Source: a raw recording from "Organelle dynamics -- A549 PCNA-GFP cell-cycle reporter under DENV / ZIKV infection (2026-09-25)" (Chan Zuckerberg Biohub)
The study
Live A549 human lung adenocarcinoma cells, endogenously tagged with PCNA-GFP, were left uninfected (well C2) or infected with dengue (C3) or Zika virus (C4) at MOI 5, with 33 fields filmed per condition. 70,000 cells were seeded per well. Imaging was in 3D on the mantis correlative label-free and light-sheet microscope.

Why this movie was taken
It is one Zika field from a systematic collection for comparing cell and organelle dynamics between conditions; it was not chosen for what it shows and may be uneventful. Left: PCNA-GFP (white), a reporter of DNA replication foci in S phase, as a projection that may not span the full cell depth, at gamma 0.55 and fixed contrast; the brightest parts can saturate. Right: label-free phase of the same field, one plane. Scale 0.227 µm per pixel; 91 frames, 30 min apart, 3 to 48 h after infection. Virus was added before filming; no clock is printed. No channel reports which cells are infected. Bleaching, drift and focus are uncorrected. Fields of one well may overlap and are not independent replicates.

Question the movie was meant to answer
How, if at all, do the PCNA signal, cell-cycle behaviour and appearance of cells in a Zika-exposed well change over these 45 h?

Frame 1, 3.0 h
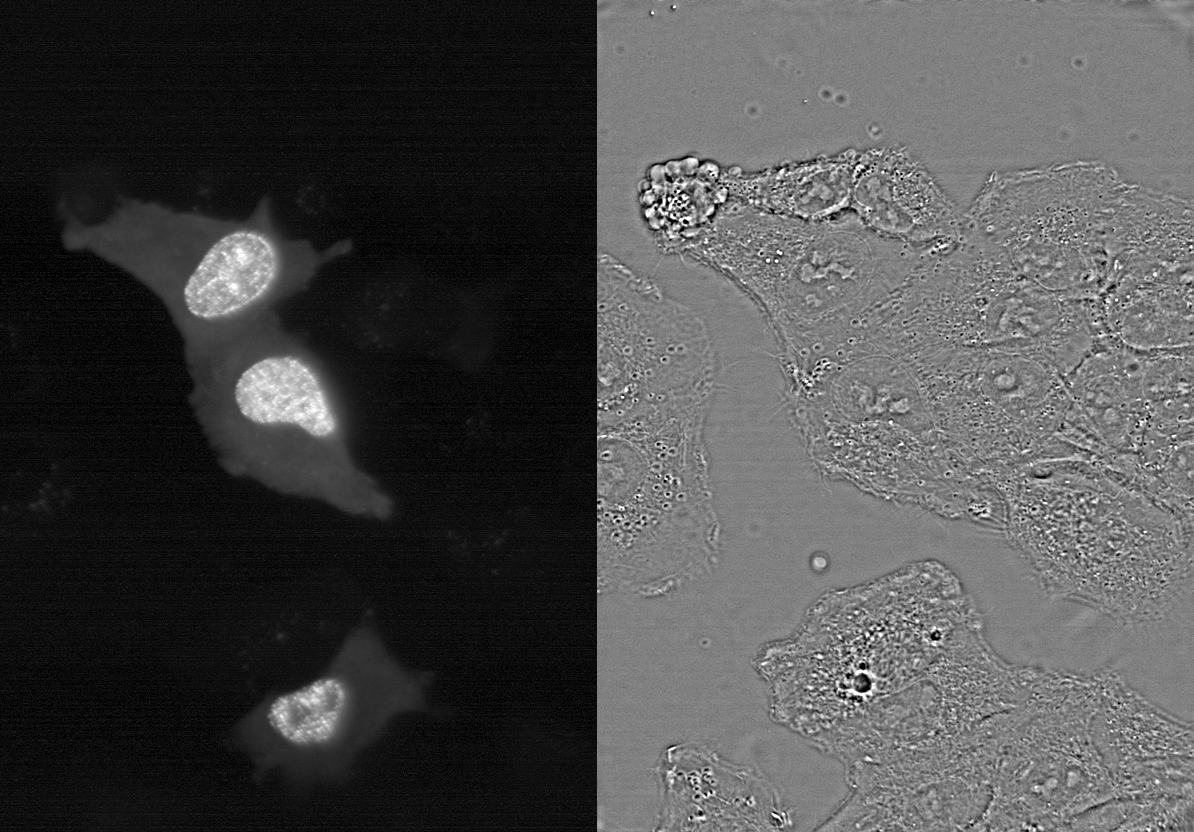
These A549 lung epithelial cells grow as flat, spread islands with free margins. PCNA forms the sliding clamp that holds DNA polymerases on the template. It is diffuse in the nucleus in G1 and G2, gathers into foci at replication sites in S phase, and disperses at mitosis. Only three cells show strong PCNA-GFP while phase reveals many more, so the tagged cells are a minority, and unlabelled neighbours cannot be staged this way.

All three labelled nuclei appear to be in S phase. The lower one is the smallest (about 200 µm²) and holds PCNA patches around large dark nucleoli, the pattern with which uninfected cells of this line begin S. The middle one is packed with fine foci, probably early S; the upper adds signal along the nuclear rim, more like mid S, though one frame cannot fix the order. A dimmer PCNA pool fills their cytoplasm, about twice as bright in the upper two as in the lower.

Zika copies its RNA on ER membranes, without PCNA, so any effect on the clamp would be indirect, through cell-cycle control, DNA damage or cell death. At 3 h the virus is probably still entering and beginning translation. The droplets and vesicles in some cells, and one rounded, heavily blebbed, probably dying cell at the upper island's tip, are therefore best treated as baseline rather than viral damage.

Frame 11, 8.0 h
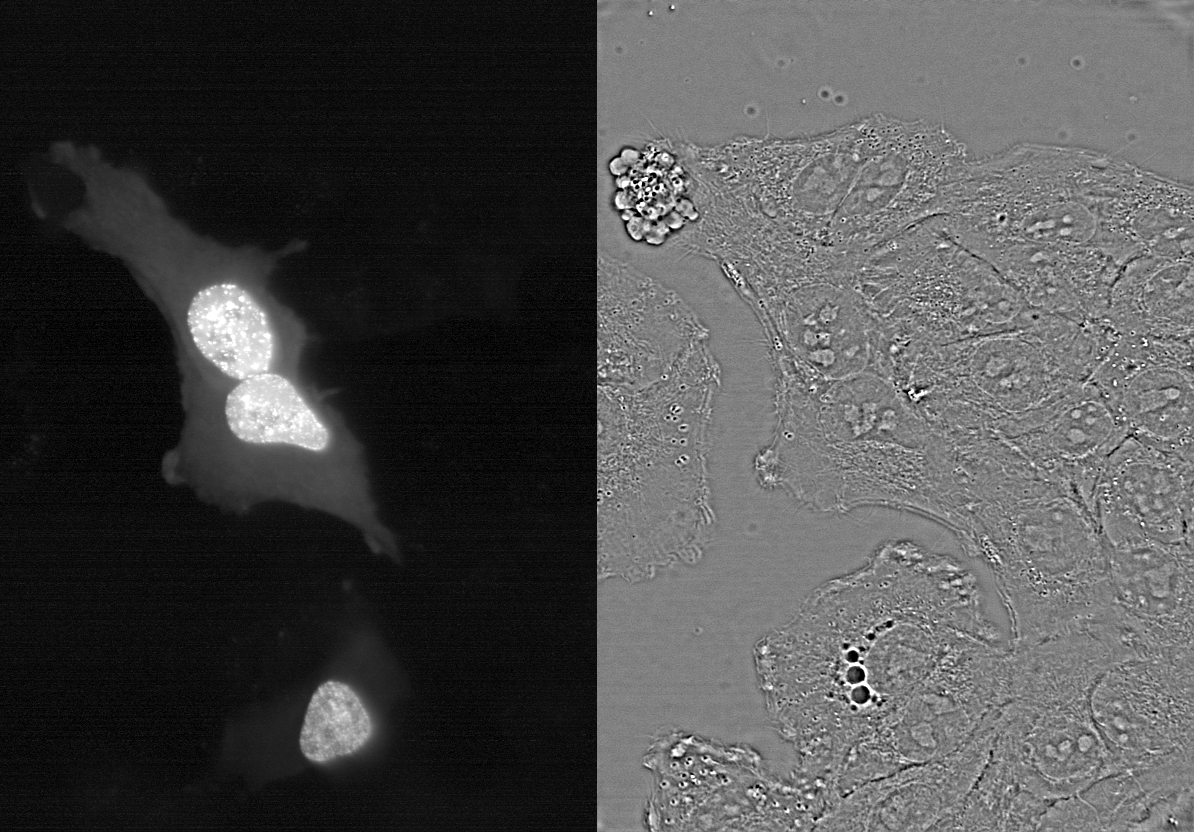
Replication is advancing in all three labelled cells, so 8 h after virus addition S phase is not visibly blocked. The upper nucleus resolves into fewer, brighter, separate PCNA foci, as expected when synthesis shifts from early-replicating euchromatin to clustered heterochromatin in mid to late S. The middle nucleus gains brighter puncta and a rim more gradually, consistent with moving from early toward mid S. The two nuclei come into contact without dividing; their differing patterns suggest separate cells, although no border shows in the PCNA signal.

The lower nucleus loses its coarse patches between 4 and 7 h and becomes finely grained while growing from about 200 to 245 µm². Uninfected cells pass through the same smoothing after their early-S patches, so this is probably progress from early to mid S, with replication sites spreading through the nucleus.

An unlabelled cell in the upper island rounds onto retraction fibres at 5.0 h and is flat again by 5.5 h, brief enough to be a division, although no chromosome plate or separate daughters are resolved. The islands spread and meet, so the cells remain motile. The blebbed body persists, fitting a gap in the upper cell's PCNA-filled extension, which probably lies under or around it. Nothing here is distinctly viral.

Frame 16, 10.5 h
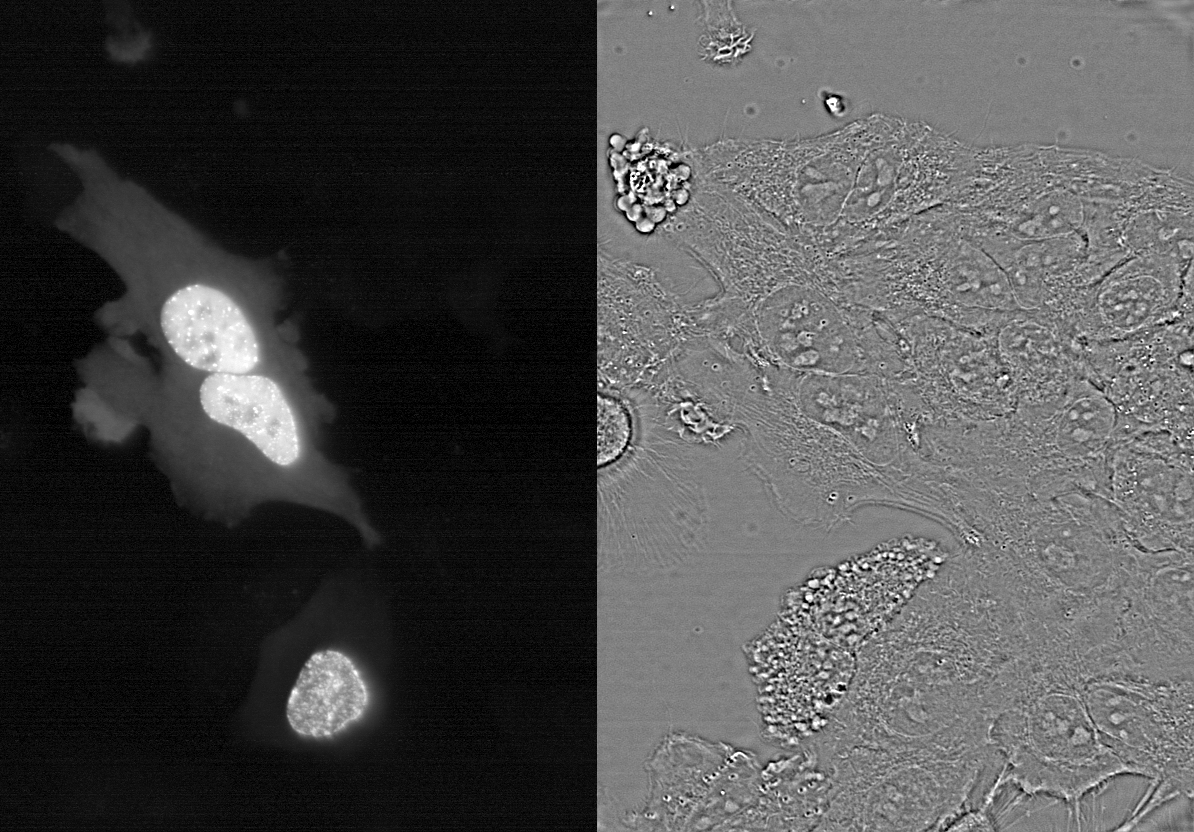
Unlabelled cells are dividing. In the upper sheet a cell is caught in anaphase at 10.0 h, with two separating chromosome bars, and two nuclei occupy the site by 10.5 h. The droplet-bearing cell on the free edge of the lower island, still spread at 9.0 h, rounds onto retraction fibres by 9.5 h and is an elongated, heavily blebbed body by 10.0 h, its droplets gathered at the middle. At mitotic exit the relaxing cortex often blebs at both poles while the furrow sweeps organelles inward, so cytokinesis explains this better than apoptosis; the blebs already flatten slightly by 10.5 h, though two daughters are not yet distinct.

The cell on the facing island rounds smoothly at 10.5 h, leaving retraction fibres, probably also to divide. A labelled cell pushes a PCNA-filled ruffle into the vacated gap.

DNA replication continues meanwhile. The upper nucleus keeps fewer foci over a more diffuse pool with dark nucleoli, consistent with late S; the middle one approaches this state. The lower nucleus, now about 310 µm², regains coarse and rim foci, consistent with moving from mid toward late S. Division and replication both proceed, so no viral effect is visible.

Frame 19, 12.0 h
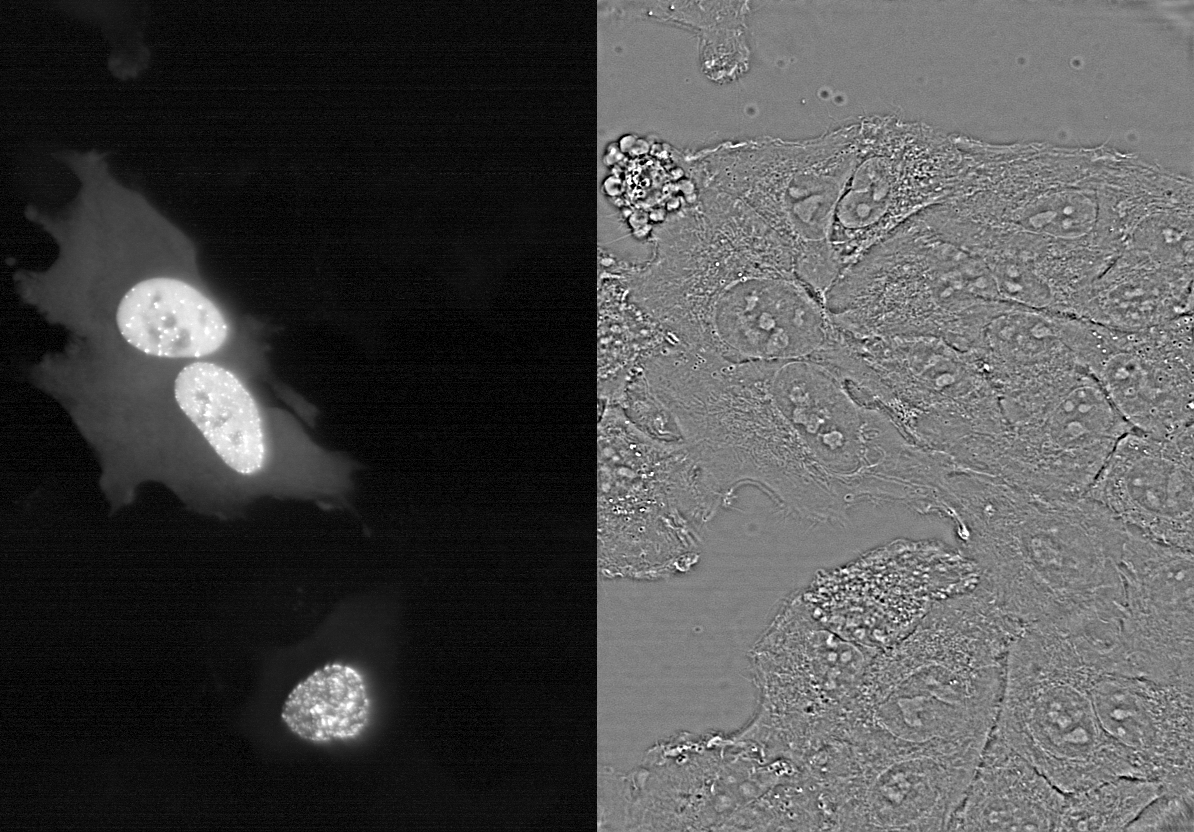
The droplet-bearing cell completes its division. Its blebs subside from 10.5 to 11.5 h, and by 12.0 h a border separates a flat daughter, with a nucleus holding several small nucleoli, from a second portion that is still granular, presumably the slower-spreading sister. Rounding, blebbing and respreading within about 2.5 h fit mitosis, in which blebs die away as adhesions re-form. The rounded cell on the facing island also gives way to flattened, granular cells from 11.0 h, suggesting division rather than death, although the field edge hides the outcome.

The upper labelled nucleus now keeps sparse, sharp PCNA foci at its rim and around nucleoli, as in late S when the last heterochromatin is copied. The middle follows with more foci. The lower coarsens into bright clumps with little diffuse PCNA between them, as uninfected cells of this line do shortly before S phase ends, so it is in late S. Twelve hours after virus addition, replication still progresses, with no clear viral effect.

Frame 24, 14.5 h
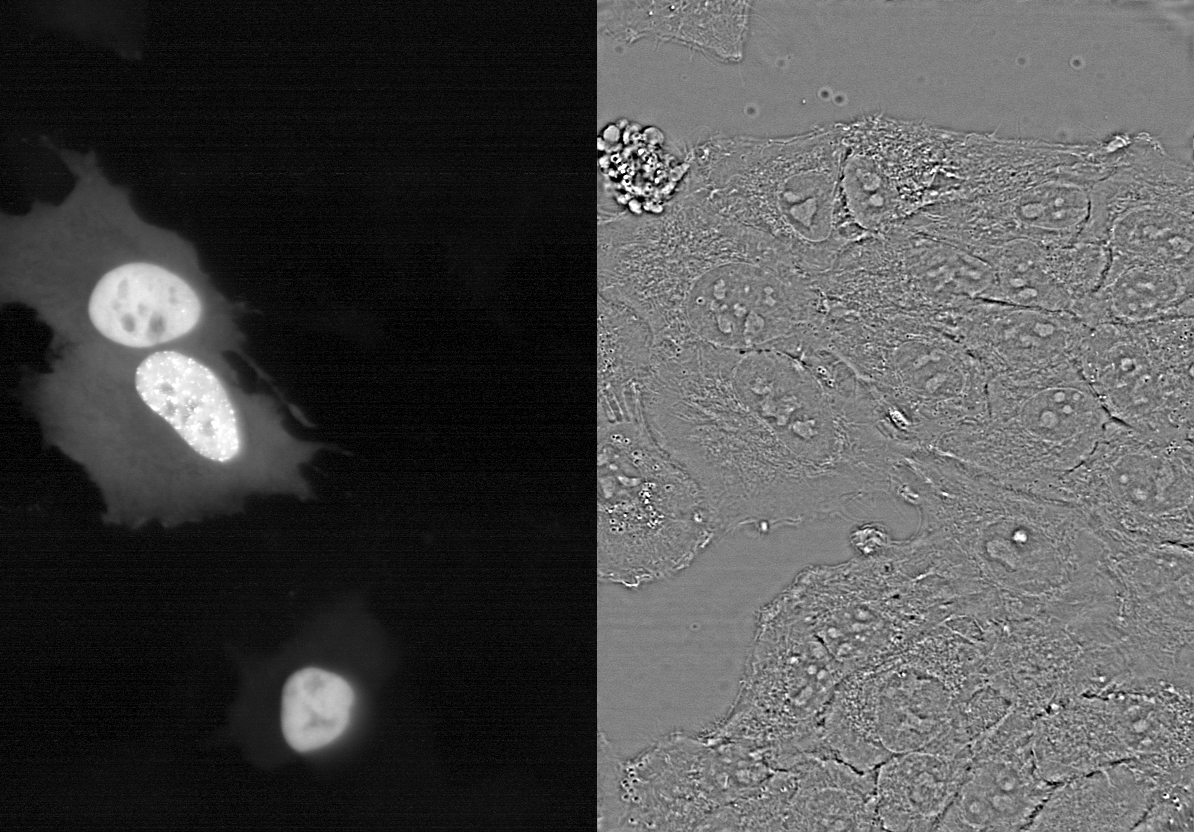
Two of the three labelled cells finish copying their DNA here, so S phase runs to completion about 13 to 14 h after virus addition. The lower cell ends abruptly: its bright PCNA clumps, still present at 12.5 h, are almost gone by 13.0 h, leaving a diffuse nuclear pool with dark nucleoli. Clamps are probably being unloaded as the last clustered heterochromatin is copied. Because nucleolar outlines stay clear, defocus is unlikely, and uninfected cells lose their last clumps just as fast. Its S phase lasted at least 9.5 h.

The upper cell loses its sparse foci gradually and is nearly uniform by 14.0 h. Both are now probably in G2, so the timing of mitosis will be informative. The middle cell is still replicating, with rim and perinucleolar foci.

Unlabelled cells keep dividing too. A lower-island cell beside the lower labelled one shows two separating chromosome groups at 13.0 h, and a new border divides the site by 14.0 h. The droplet-bearing cell's two daughters now lie flat side by side, each with a cluster of small nucleoli. No distinct Zika effect is visible.

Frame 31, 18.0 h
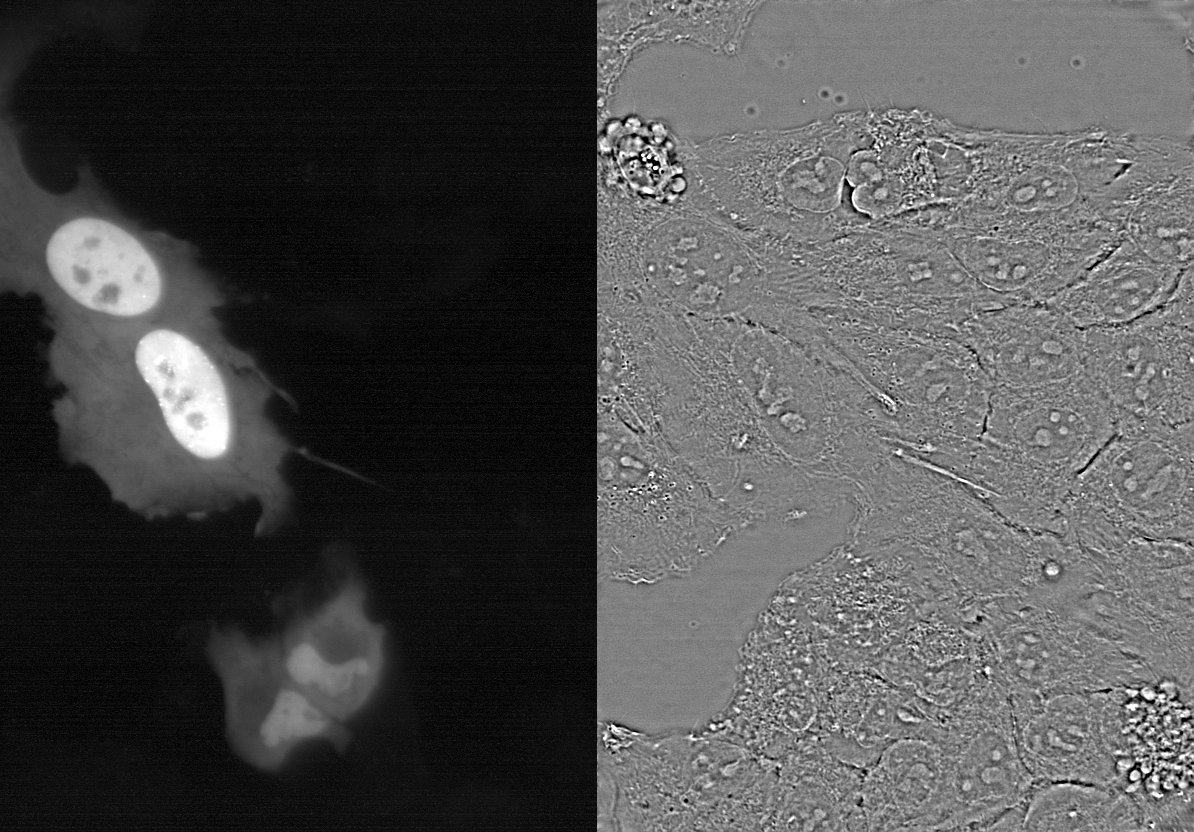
The lower labelled cell divides, confirming it was in G2. Its PCNA is nuclear at 14.5 h but fills the rounded cell at 15.0 h, showing that the nuclear envelope has broken down. Two blebbing daughters appear by 15.5 h and respread by 16.0 h as PCNA re-enters their nuclei. From loss of bright foci to mitosis took only about 2 h, close to the 129 minutes measured in HeLa cells (PMC3447815), so there is no sign of G2 arrest here, though its infection status is unknown.

The daughters are presumably in early G1, with dim, focus-free PCNA. One nucleus curves around a PCNA-poor zone; Zika's perinuclear ER factories can indent nuclei, but a vacuole or overlapping neighbour could do the same.

The middle cell loses most foci over a bright diffuse pool, approaching the end of S. The upper remains undivided with a few tiny puncta, probably in G2, though a trace of late replication remains possible.

An unlabelled cell on the lower island appears heavily blebbed at 18.0 h; dividing cells here bleb too, so I would not yet call it dead.

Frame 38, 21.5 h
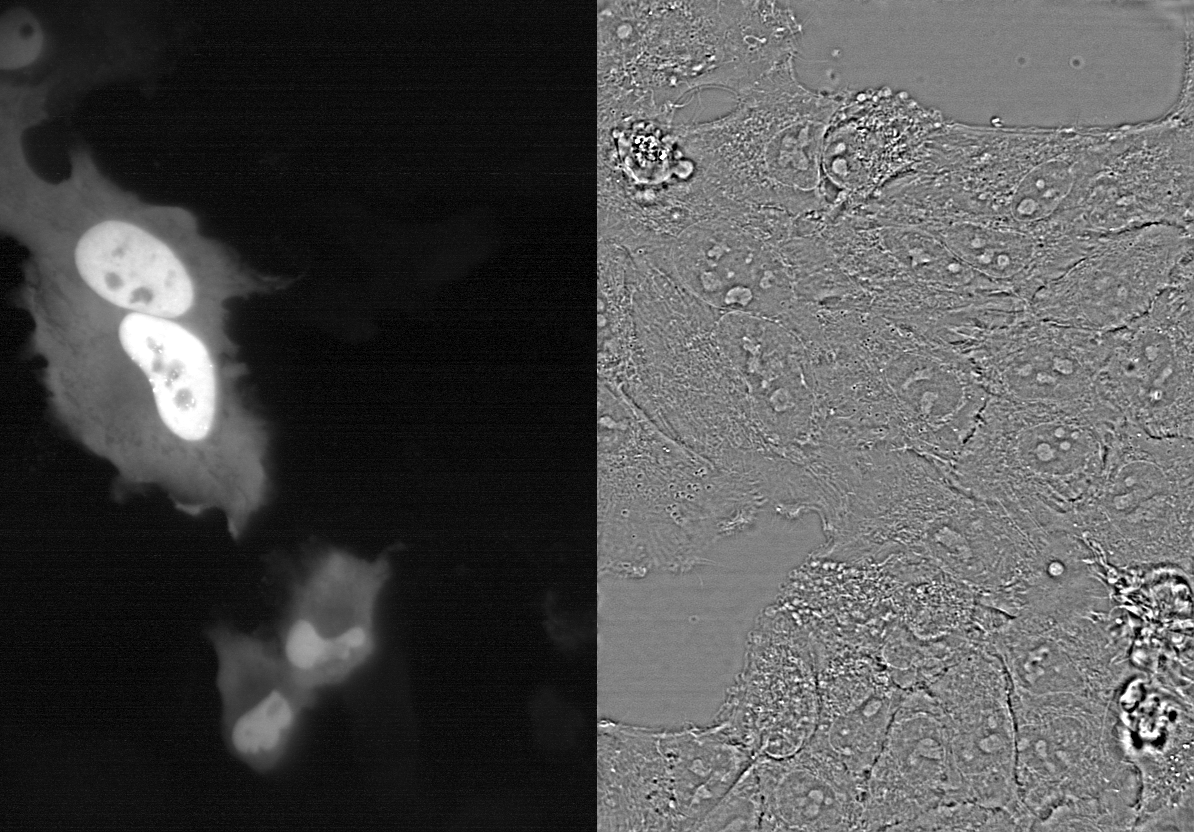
Labelled cells now diverge in cell-cycle timing. The upper cell stays undivided with smooth, focus-free PCNA and clear nucleoli more than 7 h after losing its foci, against about 2 h for the lower cell. It is probably in a long G2, perhaps from checkpoint signalling or Zika, but one cell cannot separate these from normal variation. The middle cell still keeps a few puncta beside nucleoli and at the rim over a very bright pool, so its S phase is tailing off slowly rather than finished. Its nucleus indents where the two press together.

Both daughters remain dim and without foci, consistent with G1. One nucleus now bends sharply around the persistent PCNA-poor zone, so the indentation is stable, but its cause remains open.

The blebbed lower-island cell stays contracted for 3.5 h without respreading, now favouring death. By 20.0 h a second blebbing mass on retraction fibres lies beside it, perhaps a neighbour, though division products are not excluded. Nearby islands meanwhile merge, so most cells remain motile.

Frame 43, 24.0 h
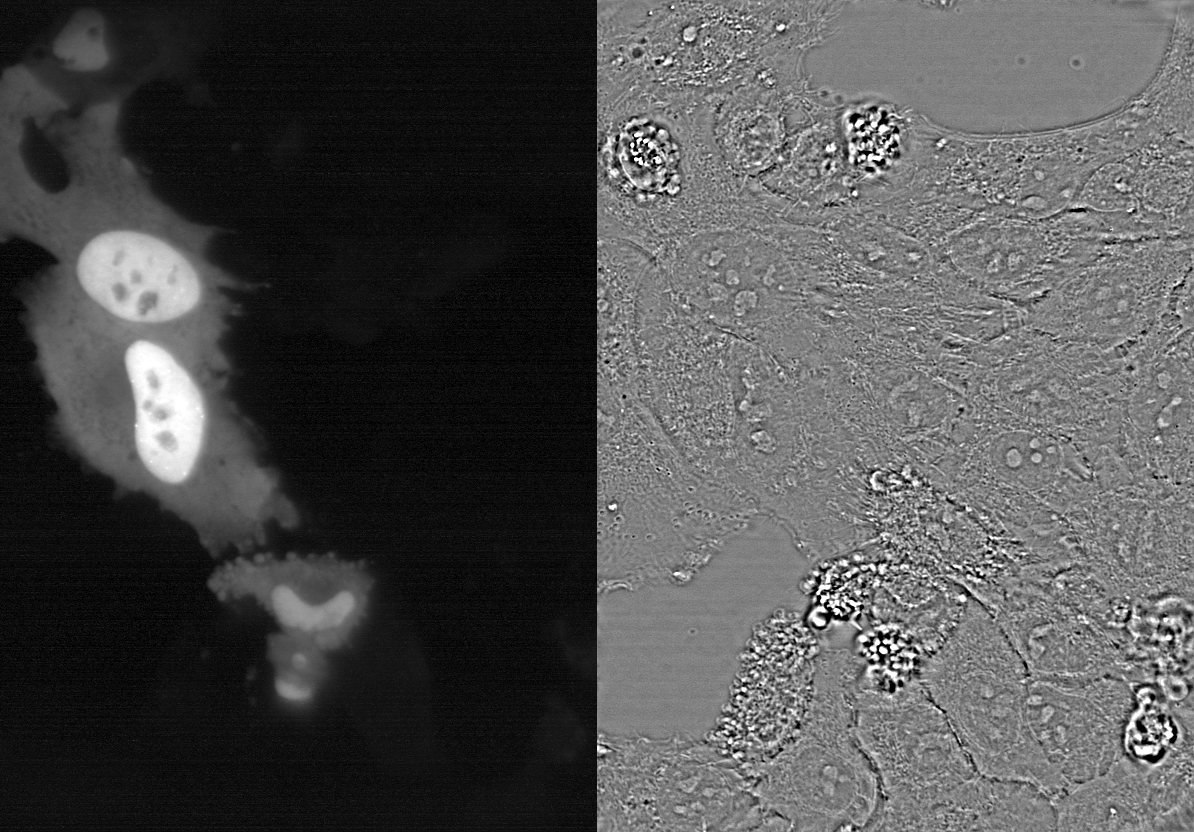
One of the lower cell's two daughters begins to die about 8 h after division, probably by apoptosis, and the other contracts. Both are spread until 23.0 h; by 23.5 h one has shrunk into a blebbed mass, its PCNA split between a bright cap and a small separate body, suggesting nuclear condensation or fragmentation. Its sister draws in to a beaded, blebbing margin but keeps an intact nucleus, so its fate is open. Neither passed through visible S-phase foci, so mitotic rounding is unlikely, though recovery remains possible.

The sister's nucleus now wraps as a crescent around its PCNA-poor zone. This strengthens the case for a large perinuclear Zika factory, but a vacuole would look similar. Unlabelled granular neighbours contract too, and another granular cell at the upper free edge collapses by 22.5 h without respreading. Such clustering is the first plausible viral effect here, unproven without an infection marker.

Beside that collapsed cell, a neighbour rounds smoothly at 23.5 h and becomes two apparent daughters by 24.0 h, so division continues. The upper labelled cell remains undivided; the middle retains only tiny puncta.

